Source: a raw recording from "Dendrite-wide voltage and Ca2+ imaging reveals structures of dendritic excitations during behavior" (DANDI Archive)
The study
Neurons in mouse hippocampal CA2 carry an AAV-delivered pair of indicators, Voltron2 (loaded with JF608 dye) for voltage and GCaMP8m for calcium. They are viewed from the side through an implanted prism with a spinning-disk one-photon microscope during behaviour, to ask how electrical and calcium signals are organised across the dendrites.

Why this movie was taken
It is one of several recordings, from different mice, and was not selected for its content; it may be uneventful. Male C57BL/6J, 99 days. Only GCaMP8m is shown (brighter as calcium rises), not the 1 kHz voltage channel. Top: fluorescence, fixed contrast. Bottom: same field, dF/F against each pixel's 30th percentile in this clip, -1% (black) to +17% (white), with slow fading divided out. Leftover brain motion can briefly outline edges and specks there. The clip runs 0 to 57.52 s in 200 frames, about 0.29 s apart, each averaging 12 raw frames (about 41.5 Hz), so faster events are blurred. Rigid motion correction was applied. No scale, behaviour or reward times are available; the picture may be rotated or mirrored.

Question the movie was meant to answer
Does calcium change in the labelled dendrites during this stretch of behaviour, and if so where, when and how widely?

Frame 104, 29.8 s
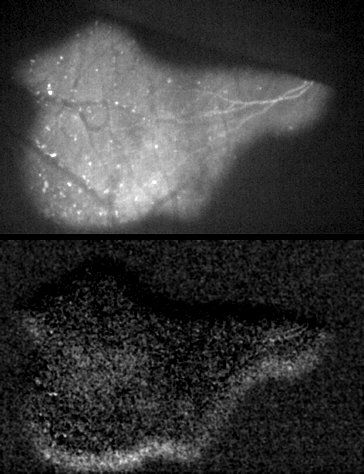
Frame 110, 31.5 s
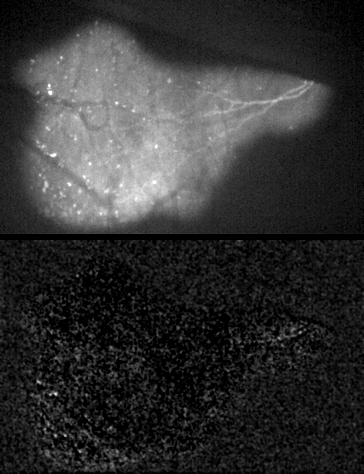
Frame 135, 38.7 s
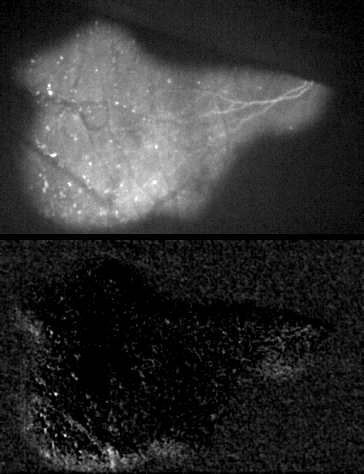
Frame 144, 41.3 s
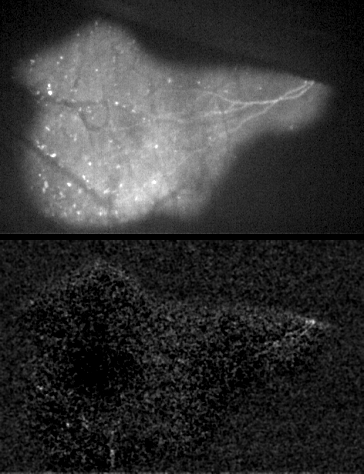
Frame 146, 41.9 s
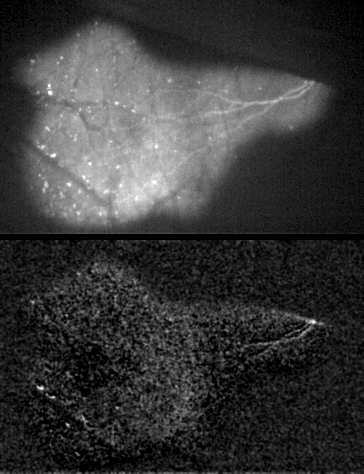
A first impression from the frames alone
One isolated calcium transient fills the whole visible arbor and is gone within about 0.6 s. My notes record both trunks and their branches rising together by about 30% at 35.3 s from baseline at 35.0 s. Under a fifth of the rise is left at 35.6 s and about 1% at 35.8 s, with no rise in distant neuropil. The frames of the event are not on these contact sheets, so the numbers come from the notes. GCaMP8m is fast, so a short spike burst or complex spike invading all branches is plausible (inference), while a long plateau is not. It is the only clear dendritic calcium event in the minute. Subthreshold activity and weak single spikes may therefore leave no resolvable calcium, or the cell was simply quiet. This is the strongest answer to the movie's question.

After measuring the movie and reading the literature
One brief calcium flash through a dendritic tree
In nearly a minute of recording, the visible dendrites of what is probably one mouse hippocampal nerve cell lit up together once, for well under a second; a short burst of impulses is the likely but untested cause.

The test that would decide the cause, aligning the 1 kHz voltage trace, could not be run. What follows separates what is seen from what is inferred.

Seen: at 35.3 s the trunk and three of three visible branches of one dendritic tree brighten in the same frame and are nearly back to rest two frames later. This is one event in 200 frames. The footprint rises 21.8% on average, about 34% in the trunk and 12-14% in the outer branches, so the first reader's 30% describes the trunk. One frame later 14.6% of the trunk rise remains, then about 1%. Distant tissue did not brighten, move or change sharpness, which excludes a jump in focus, position or light. Averaging 12 raw frames cannot draw a branched tree, and the event shows in the plain fluorescence; averaging does lower its peak and hide its order of spread.

No other frame matches its pattern at more than 2.7% of its size. Injected 10% copies were found 34 of 34 times, 5% copies 11 of 34. Single-branch events are less well excluded, especially in the upper branch (24 of 55 at 20%). The clip is also only 57.5 s of a longer recording.

Inferred: a short burst, or a few spikes, spreading from the soma side. Signal relative to local rest is lowest at the far ends under all five filter widths, but is not graded within the trunk. In C016 one isolated event lights a visible soma with apical and basal dendrites. Yet in C016 and C009 the normalised signal peaks partway along the dendrite, so the gradient is weak evidence of origin. A simple drive-and-decay model allows at most 0.26 s of drive; a long plateau is unlikely, a brief one is not excluded. Real indicator responses differ from that model.

A dendritic spike is possible: the fast CA3 kind is distal-dominant, unlike this, but CA2 slices show dendritic Na+ spikes can drive the soma. One event cannot show whether the doubled trunk is one cell or two. That weak or single spikes leave no calcium is untested.

All five other movies contain dendritic calcium events; three of five contain a comparable isolated brief one, two do not. The nearest paper opened reports arbor-wide transients as usual in CA3 in vivo. I found no print report in CA2, and the source paper was not retrievable, though it very probably analyses such events. The observation is sound and answers the movie's question, but it is ordinary.

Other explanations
1. Dendritically initiated spike, then global (about 15%). For: such fast events have half-width <0.72 s in CA3 dendrites in vivo; CA2 dendritic Na+ spikes can drive the soma in slices. Against: the CA3 events are strongest distally and weak at the soma, whereas this is strongest in trunk and proximal branches; a dendritic spike that triggers global firing would not be told apart. 2. Plateau or complex spike (about 10%). For: whole visible arbor. Against: about 1% left after 0.58 s, fitted drive <=0.26 s; CA3 putative plateaus last about 2.4 s at half-width in dendrites (different cell and GCaMP8s). A long plateau is disfavoured; a short one is not. 3. Two adjacent cells firing together: the trunk looks doubled near the tip; one event cannot separate one cell from two (a few %, and it overlaps with the main reading). 4. Focus, motion, light or splice (<1%): excluded by a check and by the same dendrites remaining bright in frame 124. 5. Processing: the 12-frame mean and 30th-percentile baseline could not create a branched footprint, and it is visible in the undivided fluorescence panel; averaging does lower the peak, hide sub-structure and set the apparent simultaneity.

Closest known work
Nearest: PMC13475495 (opened in passages): in vivo CA3 pyramidal dendrites during virtual navigation; events usually appear in most or all dendritic regions and the soma, with slow global plateaus and fast dendritic events distinguished. Same: arbor-wide transient in a hippocampal neuron. Differs: CA3, GCaMP8s, many events, soma imaged. Left as new: only that one such event is seen in CA2 with GCaMP8m, which the dataset was made to record. Others: PMC4270080 (opened in passages): CA2 slice and model work on dendritic Na+ spikes; no in vivo calcium. PMC10060165 (opened in passages): GCaMP8m kinetics, no dendritic arbor event in the passages read. PMC9249394 (opened in passages): transverse hippocampal prism imaging; no such event in the passages read. PMC6974354 (not opened, abstract opening only): V1 layer 5 tuft transients widespread and coupled to the soma.

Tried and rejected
Focus, motion and light artefact: rejected. A second arbor-wide event: none, limit about a tenth of the event. Other single-branch events: none above 5 SD, but the upper branch is weakly tested (20% copies found 24/55). Faster clearance in outer branches (8-10% versus 14.6% left): not claimed, errors overlap for single branches and it is one event. Measurements against or not helping the reading: the trunk amplitude is not graded and depends on filter width; the C013 gradient was unusable because local resting contrast was near or below zero; in C016 and C009 the normalised amplitude peaks along the dendrite rather than nearest the soma, so a simple fall from the soma is not general; soma-side residuals in C016 and C009 are 0.36-0.51, larger than the 0.19 at this trunk end; only 62-73% (C013) and 56% (C016) of active pixels took part in their isolated events. Automated peaks in C018 and C017, and C013 frame 121 and C009 frame 25, were small, slow or overlapping and not counted.

